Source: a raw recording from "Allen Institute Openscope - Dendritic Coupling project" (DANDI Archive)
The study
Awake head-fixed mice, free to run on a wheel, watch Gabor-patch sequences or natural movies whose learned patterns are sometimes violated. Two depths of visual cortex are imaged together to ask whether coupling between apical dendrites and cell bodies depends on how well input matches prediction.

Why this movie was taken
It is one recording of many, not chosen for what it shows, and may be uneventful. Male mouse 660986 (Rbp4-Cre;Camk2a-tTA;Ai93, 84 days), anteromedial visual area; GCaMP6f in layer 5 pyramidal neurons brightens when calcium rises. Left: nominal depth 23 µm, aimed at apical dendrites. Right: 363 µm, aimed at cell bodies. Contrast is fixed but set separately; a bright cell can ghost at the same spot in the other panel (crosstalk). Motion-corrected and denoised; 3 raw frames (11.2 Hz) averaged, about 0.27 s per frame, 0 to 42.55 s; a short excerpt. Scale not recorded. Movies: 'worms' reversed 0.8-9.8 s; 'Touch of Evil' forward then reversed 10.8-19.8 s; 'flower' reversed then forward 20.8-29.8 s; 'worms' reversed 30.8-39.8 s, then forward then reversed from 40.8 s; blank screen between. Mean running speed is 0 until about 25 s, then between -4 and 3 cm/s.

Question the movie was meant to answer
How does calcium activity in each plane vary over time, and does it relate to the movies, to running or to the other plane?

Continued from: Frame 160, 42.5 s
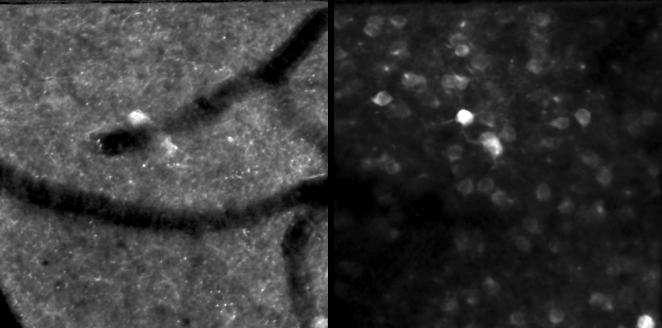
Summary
Layer 5 pyramidal neurons collect input in superficial tufts and on deeper dendrites near their somata, and GCaMP6f reports calcium from spikes and local dendritic events. Somata fired sparsely and in turn. Single neurons flared within a frame or two, sometimes filling their proximal dendrites (7.8, 21.7, 31.8 s), then usually decayed over about a second or longer.

Tufts fired in brief, branch-wide events. The best-matched tuft, converging on the large vessel, lit with the same lower-right soma at 13.9, 15.0 and 30.5 s and at no other time. Left-edge branches and a left-edge soma also rose together twice (26.5–26.8, 35.1 s). Branches and somata parted at other times: somata flared without nearby branches (14.7, 18.7, 38.3 s), and left-edge branches lit without that left-edge soma (36.4 s). Most branches shut off within about half a second, although the matched tuft stayed bright for over a second from 30.5 s.

From about 24.5 s both planes became more active, with the active area rising about sevenfold superficially and threefold among somata, and the neuropil brightened from 26.2 s. The clip ended with tufts switching off while several somata stayed intense (42.5 s).

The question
Partly. The movie clearly shows calcium varying in each plane, and overall activity in the two planes rises and falls together. One tuft–soma pair recurs three times, which favours within-cell coupling for that pair; with no traced trunk, shared drive is not excluded. The rounded superficial patches are crosstalk and cannot count as coupling.

No response followed movie onsets or reversals consistently. One upper neuron fired within a second of three of five onsets (11.2, 21.4, 31.6 s) but also at 7.8, 23.8 and 40.1 s. The strong tuft events at 15.0 and 30.5 s came before a probable reversal and inside a blank. During reversed 'worms', tufts were mostly quiet in the first showing (5.4 s) but active at similar times in the second (35.6 s).

Activity rose around the first wheel movement, starting slightly before it, although speeds stayed at or below 4 cm/s. With one transition, arousal, elapsed time and movie content are confounded. In another recording of this mouse, from a different area, activity in both planes fell by more than half after it stopped running, so movement state is a plausible contributor. Running cannot explain the event at 15.0 s. In primary visual cortex, locomotion raised tuft and somatic activity without changing their coupling (PMC6974354).

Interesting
1. Branches dim before somata (15.5, 42.5 s), as do proximal dendrites of the same cell (15.5 s). Slower somatic kinetics are known for these cells (PMC6974354), and thin processes probably clear calcium faster; I am confident of the difference, less of its cause. Filling single neurons and imaging soma, trunk and tuft during evoked bursts would test it.

2. The same limbs and soma lit together three times, in the same frame each time. This probably is one neuron; confidence is moderate to high. Branches leading a nearby soma by one frame (35.1–35.3, 41.7–42.0 s) are weaker evidence: the first pair failed to match at 26.8 and 28.9 s, and slower somatic kinetics could explain the second. Imaging the planes between the two and faster scanning of the traced cell would test both.

3. Neighbouring branches fired and faded separately (31.3, 35.6–36.7 s), while limbs of the matched tuft held together. Branch-specific events were under 3% of tuft transients in primary visual cortex (PMC6974354), so several interleaved cells are the likelier explanation; confidence is moderate. Sparse labelling with full reconstruction would separate these, and manipulating dendrite-targeting somatostatin interneurons would test inhibition.

